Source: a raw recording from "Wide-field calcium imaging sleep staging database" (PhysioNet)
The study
A collection of wide-field GCaMP recordings from 12 mice, made at 16.81 Hz and scored by the authors in 10 s epochs as wake, NREM, REM or artefact. This file is one recording of many.

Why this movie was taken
It is one minute from mouse Ms1, live, with all six epochs scored awake. The minute was picked to hold a change of state if there was one, not for anything it shows. GCaMP reports calcium, a proxy for neural activity, over the whole dorsal cortex; single cells are not resolved. Single panel, front of the brain apparently up, outside the brain black. Mid-grey is baseline, white +0.9%, black -0.9%, with one contrast for the whole movie. The whole-brain mean appears to have been removed, so shared slow waves are hidden and regions can look opposed. There are 504 frames from 0 to 60 s (about 0.12 s apart), each the mean of 2, enlarged 4-fold. Scale is not recorded. No stimulus or treatment is mentioned, and the exact mouse line is not given.

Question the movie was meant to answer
How does the calcium signal vary across the dorsal cortex and over time during this minute, and do any patterns accompany the scored state?

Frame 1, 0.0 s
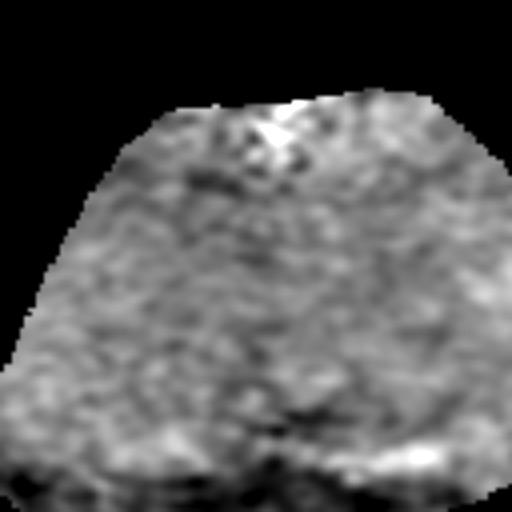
The dorsal cortex of an awake mouse is a sheet of linked areas: frontal and motor cortex toward the front, somatosensory cortex at the sides, retrosplenial cortex along the posterior midline and visual cortex behind. When neurons fire, calcium enters through voltage-gated channels and synaptic receptors, and GCaMP fluoresces more. Each point therefore pools many cell bodies, dendrites and axons. In other mouse work, callosal fibres make matching areas of the two hemispheres rise together, NREM brings large slow waves, and waking brings faster, more local activity tied to movement and arousal. This minute asks how such patterns shift while the scored state stays awake.

At this moment most of the cortex sits near its baseline in a fine, weak mottle, with no broad wave crossing it. That fits waking, but one frame cannot establish state, and removal of the whole-brain mean would hide a shared rise or fall. The strongest departures lie at the edges: a high signal at the front midline, and raised patches on both sides of posterior cortex, stronger on one side, just ahead of a low rear margin. The posterior patches could be visual cortex activity. The sharp-edged front and rear extremes may instead reflect blood in large surface veins or slight brain movement.

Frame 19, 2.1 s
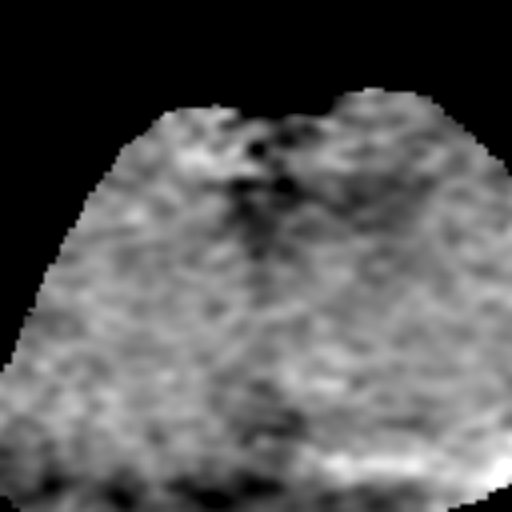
Medial frontal cortex, probably secondary motor cortex, drops below the rest of the dorsal cortex over this interval. The fall builds from about 1.4 s, spreading back along the midline and sideways into the frontal-motor cortex of the hemisphere with the stronger posterior patch. Calcium there probably declines as fewer neurons fire, perhaps around a change in movement or attention, but behaviour is not shown. With the mean removed, a rise elsewhere could contribute to the same relative fall. The opposite frontal cortex had dipped briefly near 0.4 s and recovered, so the two hemispheres are not simply moving together.

The extreme front margin flips from high to strongly low, which still suggests vessel or motion effects. The broader dip into motor cortex is harder to explain that way, although blood absorption could add to it. Posteriorly, one raised patch fades by about 1.1 s while the other persists and extends laterally, weakening the case for paired visual activity.

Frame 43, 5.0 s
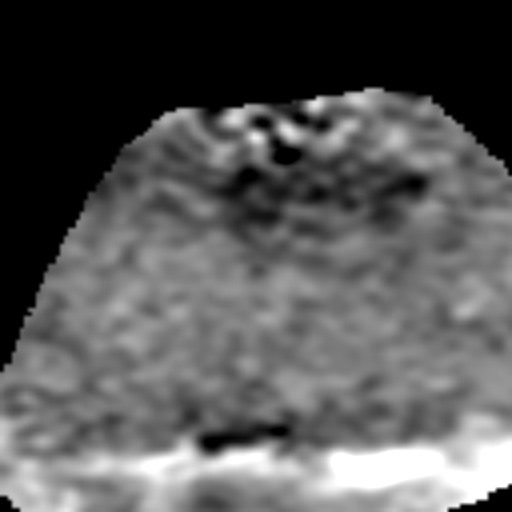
Medial frontal and motor cortex recovers and then falls again, so the earlier dip was a passing fluctuation. It has largely eased by 3.1 s, when lateral cortex, probably somatosensory, dips briefly on both sides, more broadly in the hemisphere with the persistent posterior patch. By 4.5 s the anterior cortex of both hemispheres is mildly low relative to posterior cortex, and by 5.0 s a deeper trough spans the frontal midline and reaches farther into that same hemisphere. Reduced firing in motor networks could explain the broad part.

Between 4.5 and 5.0 s the rear margin swings from low to strongly high across both hemispheres, with a sharp low strip just ahead at the midline. Such an abrupt, straight-edged pair probably reflects a small brain shift or blood change near the transverse sinus, perhaps as the mouse moved. The earlier posterior patch lies within this band, so visual activity now looks a less likely source. The rear surge could also exaggerate the frontal trough through mean removal.

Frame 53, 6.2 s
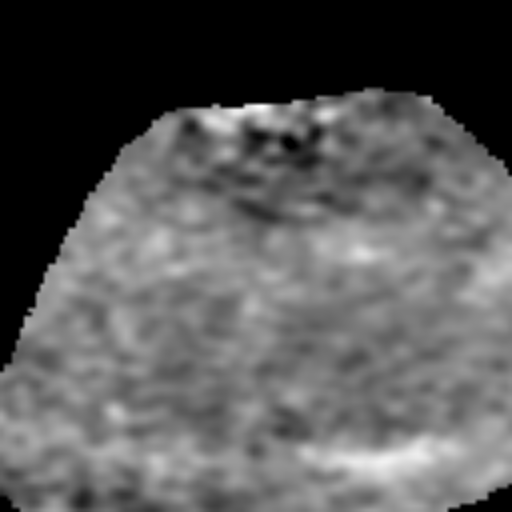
Medial frontal cortex stays in its trough for about another second, then begins to recover. A low band across the frontal midline, reaching farther into the hemisphere with the stronger rear signal, persists through 6.0 s and is clearly weaker by 6.2 s. At that point, cortex just behind it rises in patches in both hemispheres, strongest near the midline on the side of the deeper trough, while central and posterior cortex is slightly low. This could be returning activity in motor and neighbouring somatosensory networks, perhaps linked through callosal fibres, but it has only just appeared and may be passing.

The rear band fades in steps, lasting longest in that same hemisphere, and the low midline strip ahead of it largely disappears by about 5.8 s. A fast rise followed by slow decay suggests brain position or blood volume settling after a disturbance, though a calcium contribution is possible. Because the frontal trough remains as the rear signal weakens, mean removal alone is now a poorer explanation for it.

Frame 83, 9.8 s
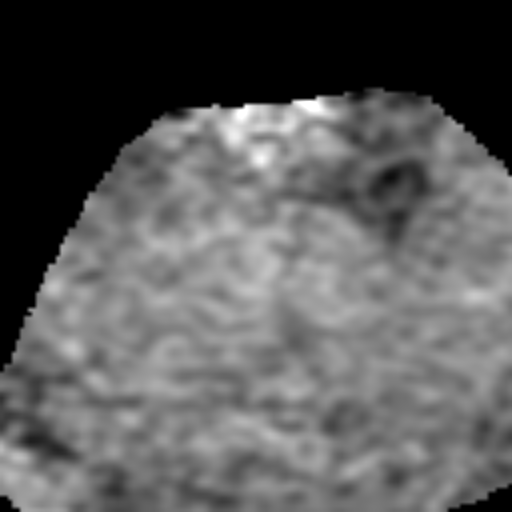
Frontal-motor cortex goes through repeated, short drops in calcium rather than one long trough. The earlier dip has largely recovered by 6.8 s, and the rise just behind it fades by 7.4 s, so it was passing. Frontal-motor cortex of the hemisphere with the rear band then falls alone at 7.4 s and is near baseline by 8.0 s. A second fall starts across the frontal midline at 8.6 s and deepens on both sides by 9.2 s. By 9.8 s the midline has recovered, leaving a compact low patch in much the same lateral territory as at 7.4 s, with central cortex slightly raised.

Motor networks probably pause and resume firing, with one hemisphere more affected. Changes within about 0.6 s are fast for blood volume, but the patch's sharp outline and backward tail could reflect a surface vessel or movement.

The rear band lingers on one side until 9.2 s, which favours slow blood-volume settling over a brief brain shift alone.

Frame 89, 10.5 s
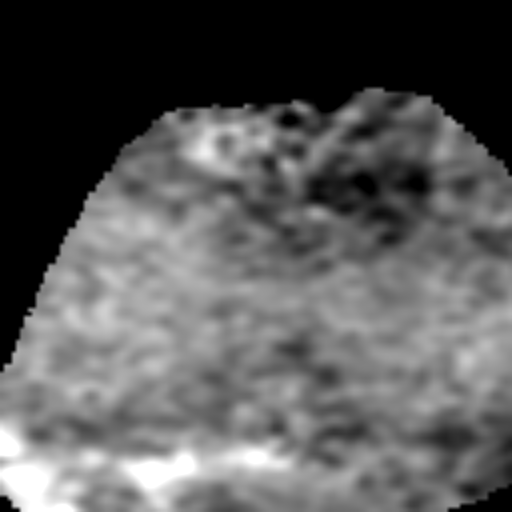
The awake cortex probably undergoes a quick physical disturbance here, on top of a frontal-motor dip that was already present. The compact low patch in frontal-motor cortex holds at about 0.3–0.4% below baseline until 10.3 s. The posterior border changes first: from 9.9 s it turns low on the side of the patch, where it had been high, and high on the opposite side. At 10.4 s the patch drops abruptly to about 0.6% below baseline with blocky edges, as a narrow low line crosses the posterior border of both hemispheres. By 10.5 s that line has largely given way to a strongly high rear band, mainly in the opposite hemisphere.

Such sharp changes at opposite ends of cortex, within about 0.12 s, fit a small brain shift moving vessel edges, perhaps as the mouse moved. The rear reversal half a second earlier suggests that a tilt or change of sinus blood had already begun. Behaviour is not shown, and a fast shared neural event remains possible. The frontal low has also spread unevenly toward the midline and backward, which could include reduced motor firing.

The patch's deepening alongside the rear jolt weakens my earlier reading of it as a motor-network pause, though its earlier onset leaves some room for one.

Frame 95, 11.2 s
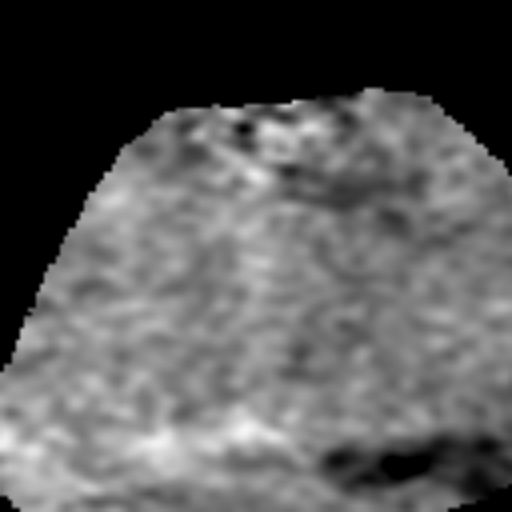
Frontal-motor cortex climbs back toward baseline, while the posterior borders of the two hemispheres settle into opposite states. The frontal low is about 0.6% deep from 10.4 to 10.6 s, eases in most frames after that and has lost more than half its depth by 11.2 s, when it is a faint band. Neurons resuming firing could produce a recovery over about 0.6 s, but so could the brain or its surface blood settling after the jolt.

At the rear, the high band fades on one side after 10.7 s. On the side of the frontal patch, the border had been low since 9.9 s, returned to near baseline for a moment at 10.5 s, and is now a compact low strip that deepens to about 0.6% by 11.2 s. The rear therefore went back to the lopsided state that preceded the jolt. A slight brain tilt, or blood shifting along the transverse sinus, would explain this better than visual activity, though one-sided visual suppression is possible. The rear low outlasting the frontal one suggests they do not share a single brief cause.

Central cortex stays near baseline with no broad wave, consistent with waking.

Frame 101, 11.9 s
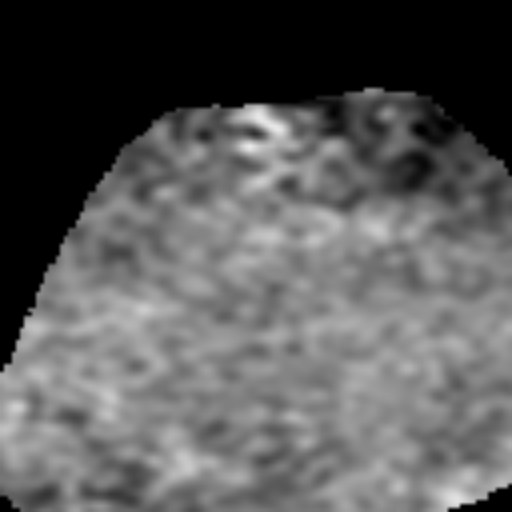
Medial frontal cortex and the cortex just behind it rise briefly, while the low strip at the posterior border ends. The strip stays deep through 11.7 s and is gone by 11.8 s. A loss that abrupt fits the brain shifting back against the transverse sinus better than slow blood drainage, so I now think the blood explanation offered at 11.2 s is less likely.

At 11.7 s the frontal midline flares, with a weaker rise spreading into both hemispheres. The narrow streak lies where the superior sagittal sinus should run, so movement may contribute. By 11.9 s the streak behind the front margin has faded, but a mild two-sided band remains, which could be motor cortex firing.

Farther forward, the lateral frontal cortex on the side of the lost strip falls, most deeply at 11.9 s. Its notched rear edge holds position from 11.7 s, suggesting a fixed vessel or other anatomical boundary. Reduced firing remains possible, but the sharp edge and nearby rear jump favour movement. Central cortex shows no broad wave.

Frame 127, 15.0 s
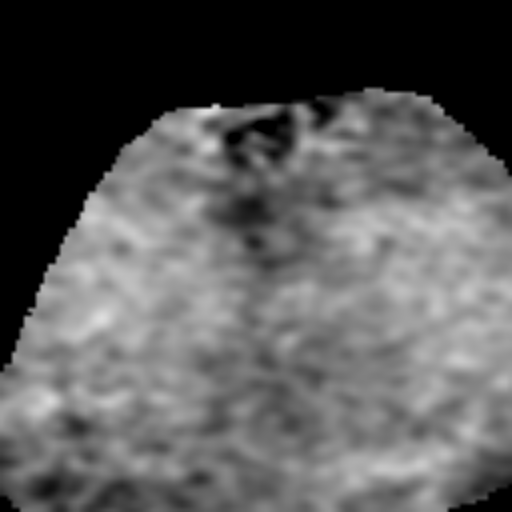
The awake cortex shifts gradually from near-uniform to a midline-versus-lateral pattern. Posterior midline cortex, probably retrosplenial, becomes mildly low by 13.5 s and broadens to both sides by 14.6 s, while lateral cortex, probably somatosensory, rises in both hemispheres from about 14.0 s. In other mouse work, somatosensory and midline networks often fluctuate in opposition, so somatosensory firing may be rising as retrosplenial firing falls. With the mean removed, either change could exaggerate the other.

Medial frontal cortex falls last: a small low at 14.0 s becomes compact and deep by 14.6 s, then extends back along the midline by 15.0 s. Its sharp front part, along the probable sagittal sinus, suggests blood or movement; softer loss behind could include reduced motor firing.

The lateral frontal low is gone by 12.4 s, as a brief shift would predict. The posterior border on that side is strongly high at 12.4 s, then fades over more than a second, so I dismissed slow blood settling there too readily at 11.9 s.

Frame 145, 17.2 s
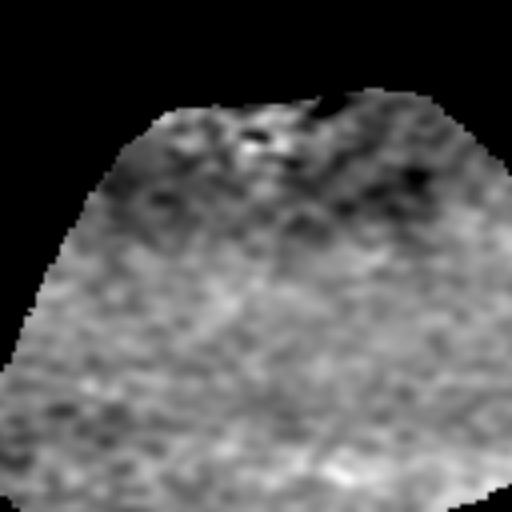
Frontal-motor cortex takes over as the main low region, replacing the midline-versus-lateral pattern. The low stays near the medial frontal cortex through 15.7 s, while somatosensory cortex remains relatively raised on both sides. A separate low patch appears in the lateral frontal cortex of one hemisphere at 16.1 s, and by 16.8 s the low spans both hemispheres. By 17.2 s the midline has partly recovered, leaving both lateral parts low, deepest where the patch began.

Reduced firing probably spreads through motor networks, perhaps coordinated by callosal fibres. The midline-to-lateral order resembles 8.6–9.8 s, so this may be a recurring motor-network pattern. Its gradual, two-sided growth fits a brief brain shift poorly, although increased blood volume could also darken frontal cortex.

The lateral rise and retrosplenial low fade as the frontal band forms, so their opposition was temporary. The rear margin on the side of that first lateral patch turns from low to high between 16.1 and 17.2 s, which could reflect blood, movement or a mean-removal contribution.

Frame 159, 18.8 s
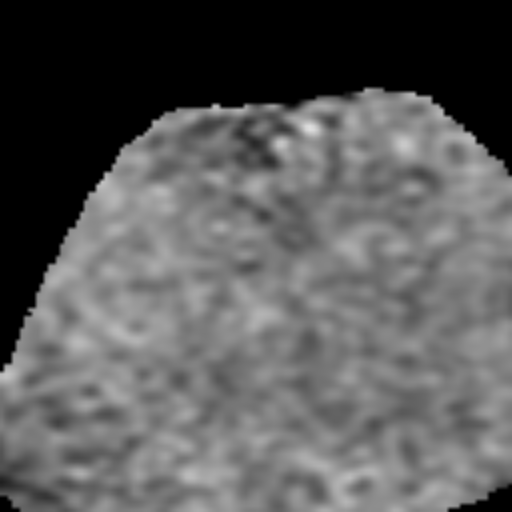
Frontal-motor cortex finishes its low phase and returns to near baseline over about a second. The two lateral parts deepen to a similar level by 17.4 s, ease from 17.8 s, and are almost gone by 18.6 s. Such a gradual, two-sided recovery would fit motor neurons resuming firing together, perhaps through callosal and thalamic inputs, and is less like a sudden brain shift.

Medial frontal cortex does more than recover. It rises well above baseline by 17.8 s, with a fainter streak running back along the midline, then fades and is patchy by 18.8 s. Medial motor firing could contribute, but the narrow streak along the probable sagittal sinus also suggests a blood or movement effect.

The one-sided high at the rear margin fades alongside the frontal low. That shared timing keeps a slow blood-volume change, or coupling through mean removal, as rivals to a purely neural account. By 18.8 s central cortex shows only fine mottle, with no broad wave.

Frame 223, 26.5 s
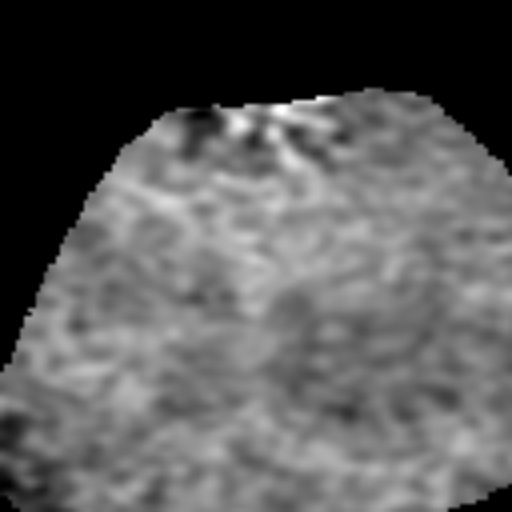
Motor cortex behind the front margin shows brief rises, probably bouts of firing in linked motor networks. At 20.2–20.5 s calcium rises at the midline and in the hemisphere with the posterior high, while the opposite motor cortex stays near baseline and its lateral frontal part is slightly low, so this bout is one-sided. It is over by 21.4 s. A weak rise on both sides follows at 23.0–23.7 s, strongest at the midline, and is fading by 24.0 s. A larger one is still growing at 26.5 s. These soft, spreading rises fit neural activity, although a low frontal margin could exaggerate them through mean removal. At 26.5 s, branching streaks that probably follow vessels add a blood or movement effect.

Posterior cortex of one hemisphere, probably visual, is high at its margin at 21.4 s, forms a broader band at 24.0–25.2 s and fades by 26.5 s. Visual firing is possible, but the opposite rear corner stays low, so slow blood change or tilt remains a rival.

By 26.5 s, central-posterior cortex on the side of that band is mildly low, perhaps reduced somatosensory or parietal firing. The front midline flips sign repeatedly, which favours vessel or motion effects. No cortex-wide wave is visible.

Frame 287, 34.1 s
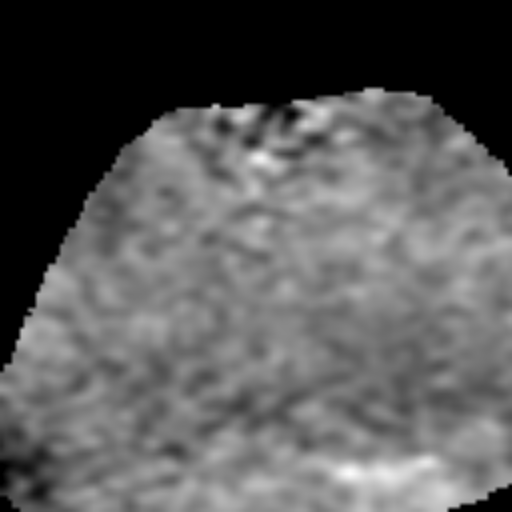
Motor cortex of one hemisphere produces the clearest one-sided rise so far, probably a burst of firing in primary motor and perhaps neighbouring forelimb somatosensory cortex. It is near baseline at 31.7 s, climbs to about 0.7% by 32.4–32.9 s and is largely gone by 34.1 s. Its soft outline, away from the flickering front midline, fits calcium better than a vessel shift. In other mouse work, limb movements activate the opposite motor cortex, but behaviour is not shown here. The mirror-image area mostly stays below 0.2%, with one brief rise at 33.6 s, so callosal coupling did not produce a symmetric response.

Before this, motor cortex rises on both sides twice, at 26.8–27.0 s (0.2–0.4%) and at 30.3–31.1 s, with posterior cortex mildly low behind it. Motor networks of the two hemispheres can thus act together, although mean removal could deepen the posterior lows. Between these, at 28.5–28.7 s, frontal-central cortex flares for about a quarter of a second as the lateral frontal edge and the rear margin darken, which fits a small brain movement. The motor-burst hemisphere's lateral frontal cortex then stays low to 30.3 s, while opposite posterolateral cortex, perhaps somatosensory, rises at 29.0 s and fades. The persistently low opposite rear corner still suggests blood or tilt.

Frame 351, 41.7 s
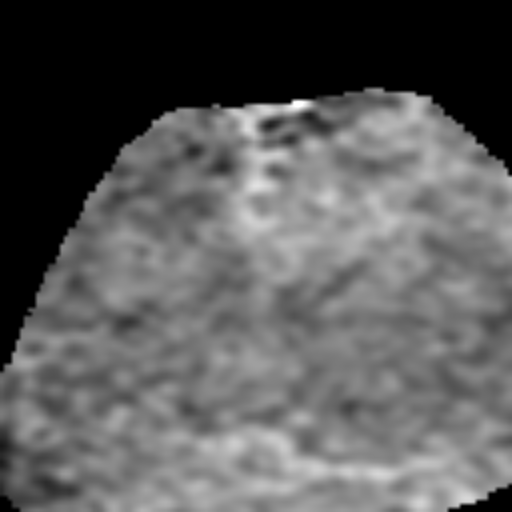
The awake brain probably undergoes another movement-related jolt at 34.4–34.5 s, after which frontal and then sensorimotor cortex become active. Motor cortex that had just burst falls to about 0.3% below baseline, while the rear margin jumps high across both hemispheres within about 0.12 s behind a thin low line, much as at 5.0 s. That rear high fades slowly and keeps its spread across the midline, gaining an arched front edge by 40.4 s, which suggests venous sinus or exposed midbrain more than visual cortex.

About 1.5 s later, at 36.0–36.5 s, medial and motor cortex rise on both sides by 0.2–0.5%, with a narrow midline streak and paired lows in central cortex. Motor networks could be firing together; blood drawn in by activity around the jolt, or mean removal, could contribute to the lows.

At 37.9 s a soft rise appears in the hemisphere opposite the 32.8 s burst, probably in limb somatosensory cortex. It reaches about 0.3%, against 0.1% at the mirror site, and is gone by about 39.2 s, while lateral frontal cortex across the midline is low. By 41.7 s medial frontal cortex and the motor-burst hemisphere's frontal cortex are raised while the opposite frontal cortex is low. Uneven motor firing could explain this, but the beaded midline streak suggests the sagittal sinus contributes.

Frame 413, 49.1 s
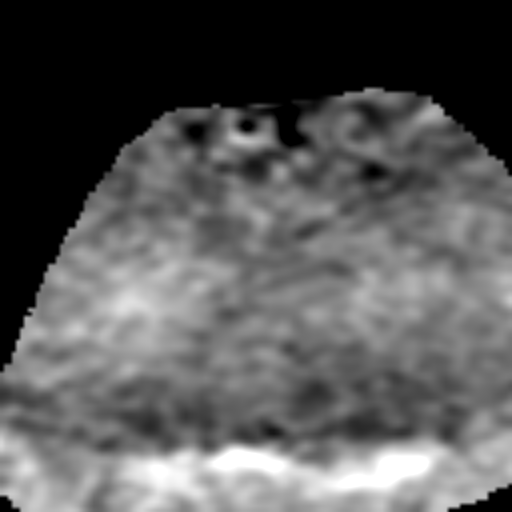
The awake cortex probably enters a bout of movement at 48.8 s, with sensory activity and physical disturbance arriving together. Within about 0.12 s a bright midline streak flares, one lateral frontal area turns sharply low, and somatosensory cortex begins to rise on both sides. The paired rises peak at 48.9 s, near 0.7% in the hemisphere that rose at 37.9 s and 0.2% in the other, and have lost more than half of that by 49.1 s. Their soft, matching shape fits neurons firing to limb or body input, although behaviour is not shown.

By 49.1 s the streak has gone, the rear margin is intensely high behind a low band crossing both hemispheres, the front margin has broken into deep low spots, and the long-low rear corner has turned high. Such changes at opposite ends of cortex resemble the jolts at 5.0 and 34.5 s and favour a brain shift; mean removal could exaggerate the contrast.

Beforehand the frontal balance kept changing: the asymmetry of 41.7 s was gone by 42.9 s, then briefly reversed at 43.5 and 47.4 s. Medial cortex stayed mildly raised, but at 44.4 s this was a narrow streak running far back along the midline, which fits the sagittal sinus better than motor firing.

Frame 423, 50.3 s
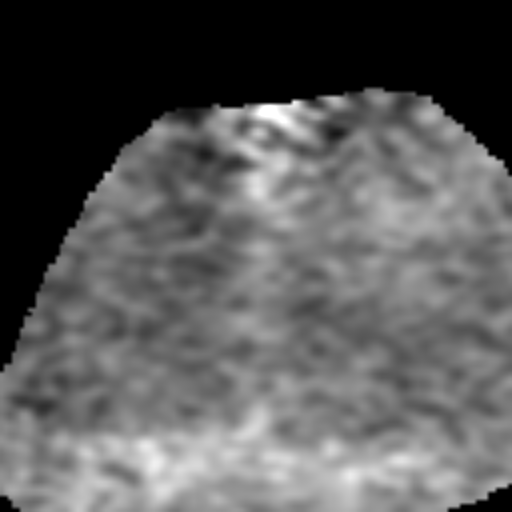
Somatosensory cortex winds down its paired activity over about half a second, while frontal-motor cortex becomes unequal between the hemispheres. The larger rise has lost most of its height by 49.3 s, flickers at about 0.1% until 49.6 s and is gone by 49.7 s; the smaller one is only intermittent by then. The low strip ahead of the rear margin fades over much the same time, so timing does not separate a bout of firing from the physical jolt, and only the soft outline still favours neurons. The rear high lasts longer and becomes diffuse, as settling blood might. From 50.1 s cortex at the site of the larger rise slips about 0.1–0.2% below its earlier level.

Frontal-motor cortex is low on both sides at 49.7 s, then mainly in the hemisphere of the stronger somatosensory rise by 50.0 s, easing by 50.3 s. The opposite side recovers and is mildly raised, repeating the asymmetry at 41.7 s. Motor firing may fall on one side, but the low's sharp midline edge and streaks suggest vessels or movement contribute. The frontal midline flips from low to high by 50.1 s, and a faint streak extends backward along the probable sagittal sinus, so this part is probably not mainly neural.

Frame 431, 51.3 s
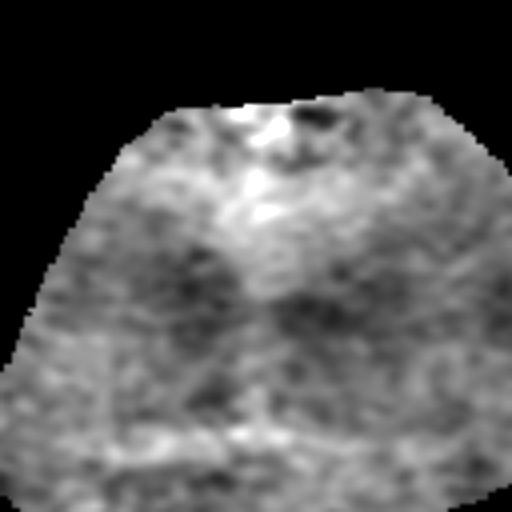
Medial frontal and motor cortex rises on both sides while central cortex, probably limb somatosensory, falls on both sides, replacing the left-right imbalance. At 50.5–50.7 s the rise is mainly a narrow midline streak. It spreads into a faint band by 50.8–50.9 s, then strengthens into a wedge tapering backward along the midline by 51.2 s and holds at 51.3 s. A weaker wedge with paired lows at 36.0 s likewise followed a jolt by about 1.5 s, so this may be a recurring network pattern. Its soft, two-sided spread fits secondary motor neurons firing together, so the midline signal may be more neural than I judged at 50.3 s. The bright beads within it still suggest the sagittal sinus.

The paired lows appear by 50.6 s, while lateral motor cortex is still near baseline, so mean removal of the frontal rise cannot alone explain them. They take in the sites of the 48.9 s somatosensory rises, which are now 0.3–0.4% lower than before the jolt. Somatosensory firing may be falling after its bout. Alternatively, that bout may have drawn in blood: in awake mouse cortex, haemoglobin rises within 1–2 s of a stimulus and such changes modulate detected fluorescence (PMC5003860).

The rear high narrows to a thin, arched line, consistent with blood or position settling along the posterior border.

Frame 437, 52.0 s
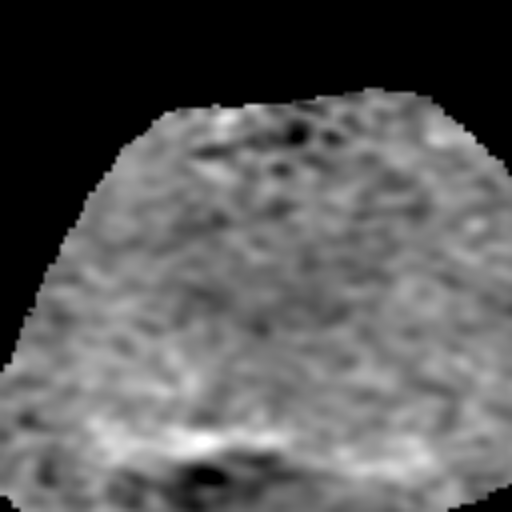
Medial frontal and motor cortex ends its two-sided rise in just over half a second, and the paired central lows fade with it. The wedge flattens into a soft band across both hemispheres by 51.4–51.5 s, weakens to a midline streak by 51.8 s and is gone by 51.9 s. Motor neurons probably stop firing together, leaving GCaMP to decay as calcium is cleared. The midline beads vanish while the band persists, then return at 51.7 s, so they are probably a separate signal from the sagittal sinus.

The central lows shrink toward the midline by 51.5 s and are faint by 52.0 s. That is fast for blood volume, so reduced somatosensory firing is now the likelier cause, although their shared timing with the frontal rise leaves room for mean removal.

The rear line stays high while a low patch just behind it deepens on one side. This contrast is growing, which corrects my reading of settling at 51.3 s; sinus blood or a slow brain shift could explain it.

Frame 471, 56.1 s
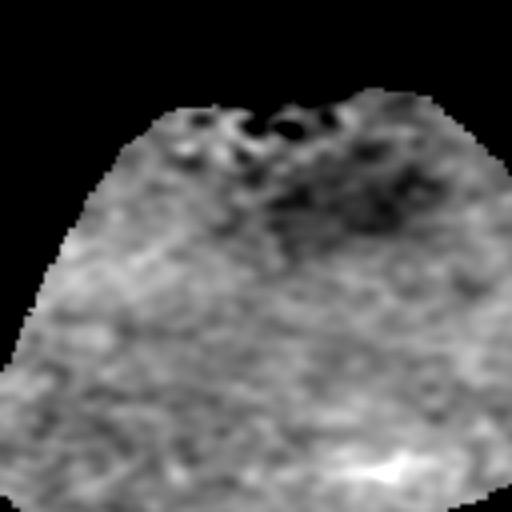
Frontal-motor cortex goes from balanced to strongly lopsided, one hemisphere rising before the other falls. Medial and motor cortex of both hemispheres is mildly low, by 0.1–0.2%, at 52.2–52.6 s. A second mild dip at 53.1–53.6 s is deeper on one side for only a moment, at 53.3 s, and is over by 53.9 s. That same side then rises to about 0.3% at 54.4–55.1 s while the other stays near baseline. From 55.3 s the other side falls, reaching about 0.5–0.6% below baseline by 55.8–56.1 s, from the midline outward, with lateral sensorimotor cortex across the midline mildly raised. Motor networks are probably firing more on one side and then less on the other, perhaps as movement or posture changes, though behaviour is not shown. Mean removal should not favour one hemisphere, so the imbalance is real, but the trough's sharp edge near the midline leaves vessels or movement as contributors.

The high line and low patch at the rear border persist through 53.3 s and fade over the next two seconds, which favours slow sinus blood or position settling. A compact rear high then strengthens on the side of the new trough, so tilt or a local blood change could link them.

